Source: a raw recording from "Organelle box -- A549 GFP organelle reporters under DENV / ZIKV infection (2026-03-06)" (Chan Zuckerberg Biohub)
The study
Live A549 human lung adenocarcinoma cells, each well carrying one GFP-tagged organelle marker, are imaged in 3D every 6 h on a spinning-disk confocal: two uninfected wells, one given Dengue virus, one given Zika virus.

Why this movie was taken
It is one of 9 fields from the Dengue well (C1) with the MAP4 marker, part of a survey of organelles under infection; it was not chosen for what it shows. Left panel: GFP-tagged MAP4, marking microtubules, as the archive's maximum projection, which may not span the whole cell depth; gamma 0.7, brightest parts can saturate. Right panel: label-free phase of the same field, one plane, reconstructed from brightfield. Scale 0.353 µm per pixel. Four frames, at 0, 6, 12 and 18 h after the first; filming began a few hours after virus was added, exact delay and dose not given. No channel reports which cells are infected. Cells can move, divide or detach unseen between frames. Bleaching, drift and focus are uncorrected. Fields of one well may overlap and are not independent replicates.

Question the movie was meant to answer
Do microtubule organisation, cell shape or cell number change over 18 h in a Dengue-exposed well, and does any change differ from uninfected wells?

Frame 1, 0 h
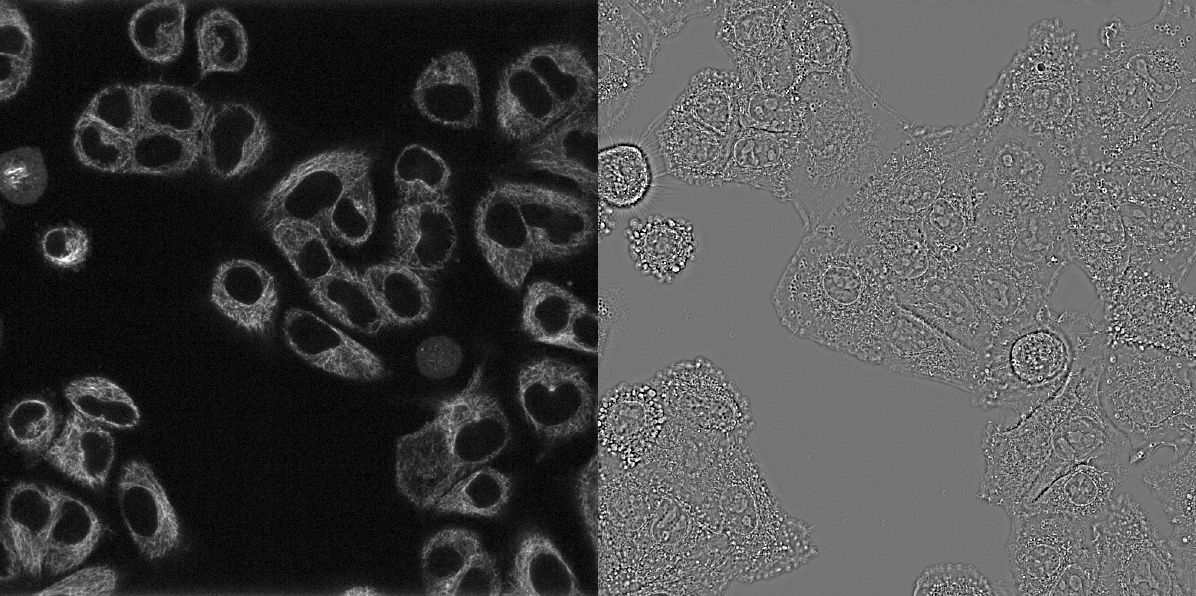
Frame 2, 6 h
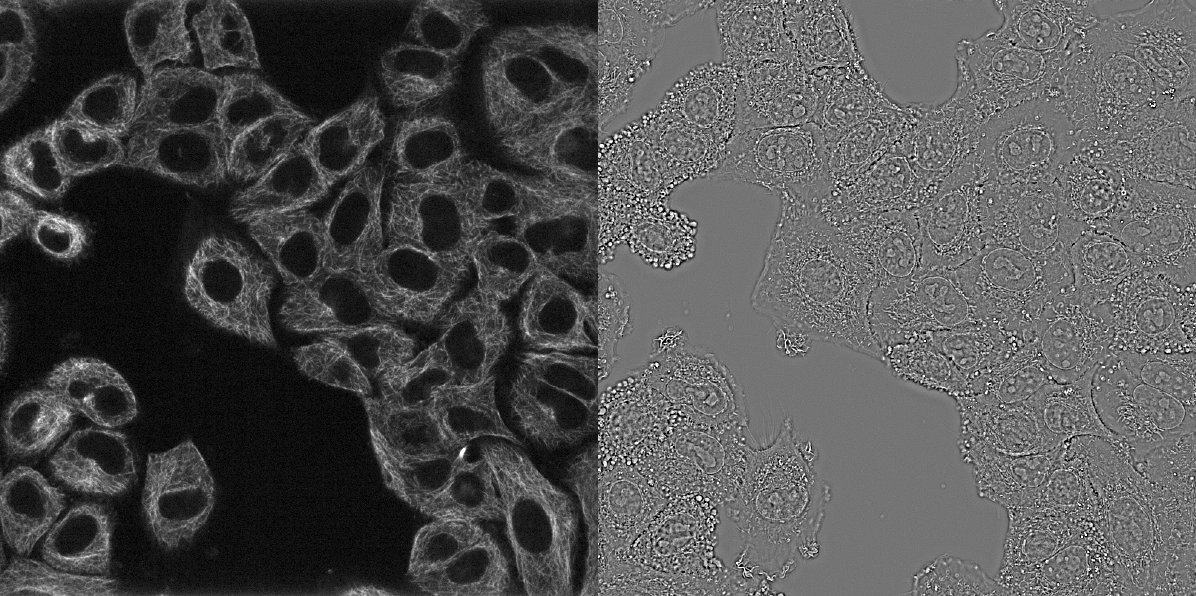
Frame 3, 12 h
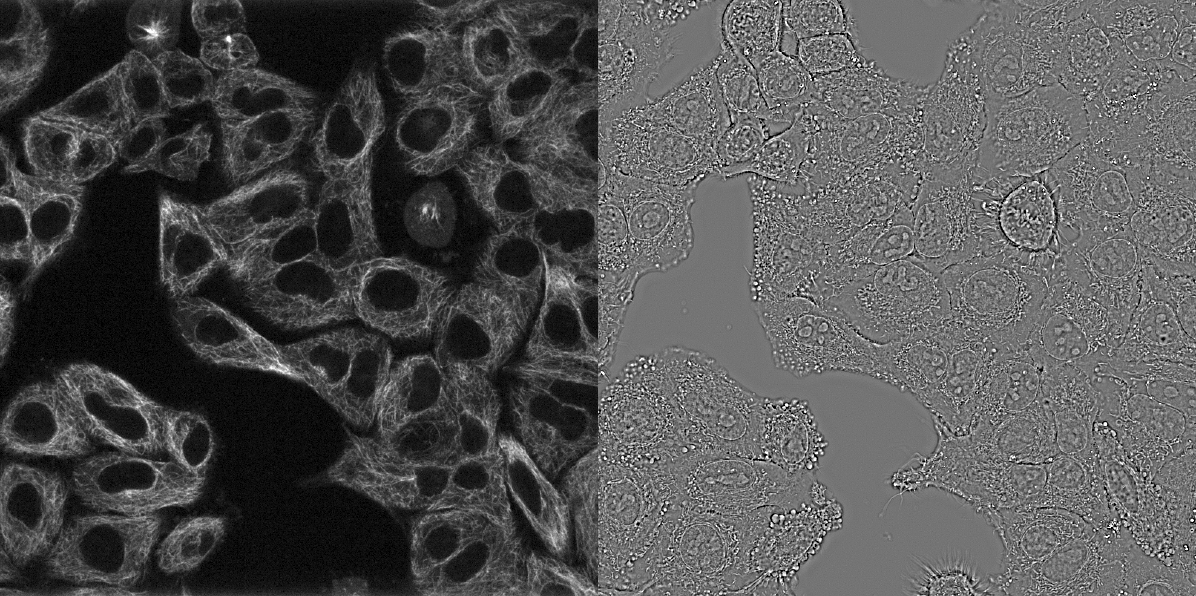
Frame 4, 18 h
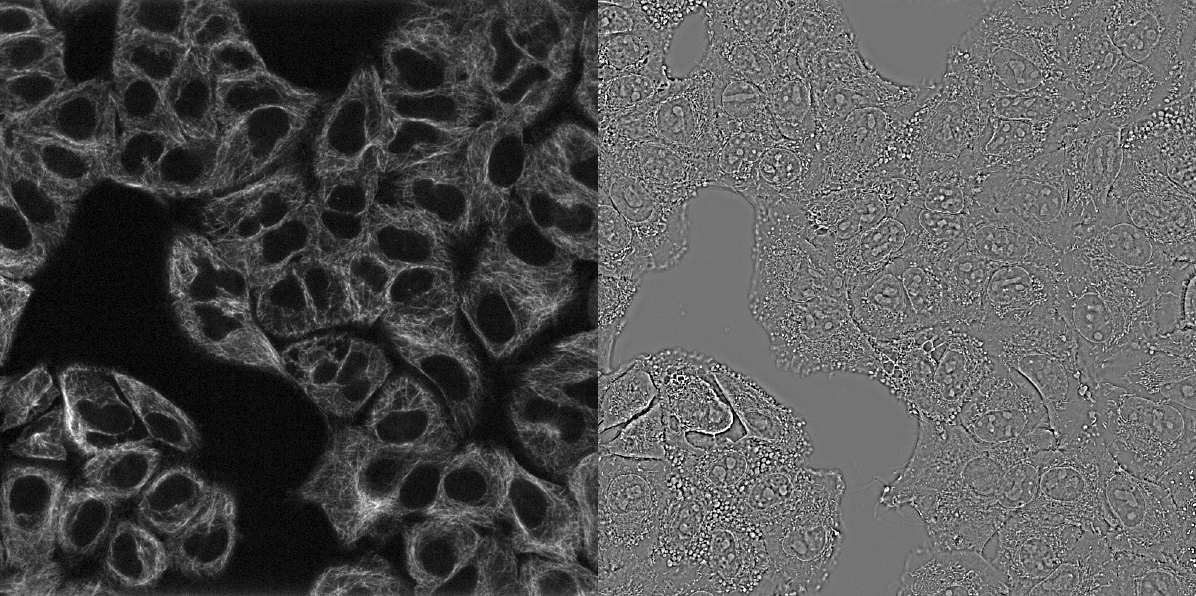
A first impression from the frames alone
Clustered vacuole-like inclusions appear by 18 h, the clearest in a cell with two nucleus-like voids. Seen: at 18 h round phase inclusions cluster in a few cells, and in the edge cell MAP4 filaments run around small voids next to two larger nucleus-like voids. At 12 h a cell at the same site already has two large voids but no comparable small ones. Notes report a packed cell in a second Dengue field at 18 h and only smaller inclusions in four uninfected fields. Established: endosomal swelling, macropinocytosis or ER dilation can make vacuoles, and Zika causes vacuolation in other work. Inference: the inclusions may be swollen organelles displacing microtubules, starting in a few infected or stressed cells. The two voids also raise the possibility that a binucleate cell is prone to this. Dengue cannot be blamed from so few cells.

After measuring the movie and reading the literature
Bubble-like vacuoles in a few virus-exposed cells
By 18 hours three lung cancer cells in two of three Dengue-exposed fields had clear bubbles about 2-3 micrometres wide that were absent six hours earlier, and one Zika-exposed cell had such bubbles at 12 hours but not at 18; none were found in two uninfected fields, but cells this rare could be missed there by chance, so the virus cannot be blamed.

No channel marks infected cells, organelles or DNA, so what these vacuoles are and why they form is untested. What is seen is this. Two cells of the main Dengue field acquired clear, walled vacuoles between 12 and 18 h, among about 39 nucleus-like voids. In the clearest, at the island edge, dark lumens about 3 µm across share thin bright walls beside two voids with nucleoli. Six hours earlier they were absent: phase at the two measured sites fell from 0 and 0 to -48 and -8 grey levels with no frame shift, and a drift-tolerant search agrees. MAP4 in those lumens is 0.48 and 0.30 of the surround, against about 1.07 at random positions. Lipid droplets and blebs are bright in phase and explain this poorly.

Microtubule exclusion does not generalise: over ten called lumens the ratio ranges from 0.30 to 1.42 and only one is below the 5th percentile. The claimed further central-island cells did not hold up.

Of five other movies, two show clear cases. In a second Dengue field a granular edge cell became packed with vacuoles by 18 h. In a Zika field one cell had about eight at 12 h and none at 18 h, at similar local sharpness, though leaving the single phase plane is possible. A third Dengue field is equivocal. Two uninfected fields show only smaller dark granules and two doubtful candidates. With labels shuffled, 10 of 47 candidates were called vacuoles, none of them among nine uninfected candidates; masking was incomplete. At three clear cells per roughly 110 Dengue voids, none in about 61 control voids is expected by chance nearly one time in five (arithmetic), and simple darkness does not separate conditions. With one well per virus, a virus effect is not shown.

The best explanation is swelling of a fluid-filled compartment, endosomal, macropinocytic or ER; sporadic stress is as likely a trigger as infection. The binucleate idea stays open.

The record has no paper. The nearest opened work reviews lethal ER-derived vacuolation by Zika; Dengue vacuolates blood phagocytes, and A549 cells vacuolate under a drug without virus (abstract). Left as new are isolated vacuolated cells in a Dengue A549 well and one apparent reversal with Zika, neither found in print in ten searches. The decisive check is blind scoring of all fields and of the VPS35 wells, with viral antigen and dextran uptake.

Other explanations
1. Sporadic or stress vacuolation unrelated to virus (imaging, crowding, MAP4-GFP), about 45%. For: very few cells; control absence not significant. Against: no case in 2 uninfected fields.
2. Intercellular clefts or pockets beside retracting cells, about 12% for the index cell. For: such clefts exist in the main lower-left group, in DENV_4 and in ZIKV_7 at 18 h. Against: index lumens are small, grouped, walled and inside MAP4-labelled cytoplasm.
3. Lipid droplets or surface blebs/debris, below 5%. These are bright in phase, the lumens dark.
4. Focus, drift or projection artefact, below 5% for appearance in the main movie. Phase is one plane, so a lumen can enter or leave it; the MAP4 projection supports the index lumens independently, but it may not span the cell and does not show all lumens. Index-area sharpness rose 24.0 to 29.7 at 18 h, which the vacuole walls themselves would raise but which does not exclude a small focus change. The Zika disappearance could still be a plane effect, about 20%.
5. Binucleate cells are prone: cannot tell. 2 of 4 clear cells have paired nucleus-like voids, but pairs are common in all fields and were not counted.

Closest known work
Nearest opened: PMC6971992 (passages), a review citing Monel 2017: Zika causes extensive ER-derived vacuoles and paraptosis-like death. Same: large cytoplasmic vacuoles seen by time-lapse. Differs: Zika, extensive and lethal; here 3 Dengue-well cells and 1 Zika-well cell that lost them. Monel itself (PMC5470047) was not available.
PMC7508361 (passages opened): Zika in human myoblasts, strong vacuolisation by EM at 48 h. Differs in cell and time.
PMC8121593 (passages opened): Dengue coculture raised vacuolated blood cells from 24% to 83% at 24 h, linked to TNF-alpha. Differs: blood phagocytes, stained smears.
PMC5829438 (passages opened): Dengue cytopathic effect in retinal epithelial cells by 48 h; vacuoles not described in the passages returned.
PMC9640912 (passages opened): live ER reporter in Dengue infection; no large lumens described in the passages returned.
PMC13288479 (passages opened): Zika/West Nile in A549, replication vesicles at the MTOC in a microtubule cage; a different structure.
PMC9267113 (abstract only): drug-induced macropinosome vacuoles in A549 without virus.
PMC11581322 (abstract only): transient vacuolisation with BK polyomavirus in renal cells.
Left as new: isolated vacuolated A549 cells in a Dengue well with microtubules running round the lumens in one of them, and loss of vacuoles in one Zika-well cell.

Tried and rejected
Radial-wall detector: too strict (1 lumen in the main movie at 18 h); loosened, it scored non-vacuole structures. Connected-component detector: recovers the visible Zika, index and DENV_5 lumens, but raw counts do not separate conditions (6 candidates in DENV5 at 12 h, none called vacuole). Deepest-dark-blob statistic: does not separate conditions either. Drift-tolerant MAP4 minimum: uninformative. Uninfected fields contain dark granules, about 1 µm by eye, and two larger candidates (2.0 and 3.1 µm) scored 'maybe'; four other 'maybe' candidates were in virus fields, one of them DENV0 at 0 h and one DENV5 at 0 h. 'Few other central-island cells' and DENV_4 as a clear repeat: rejected. Treating fields as independent replicates: rejected.

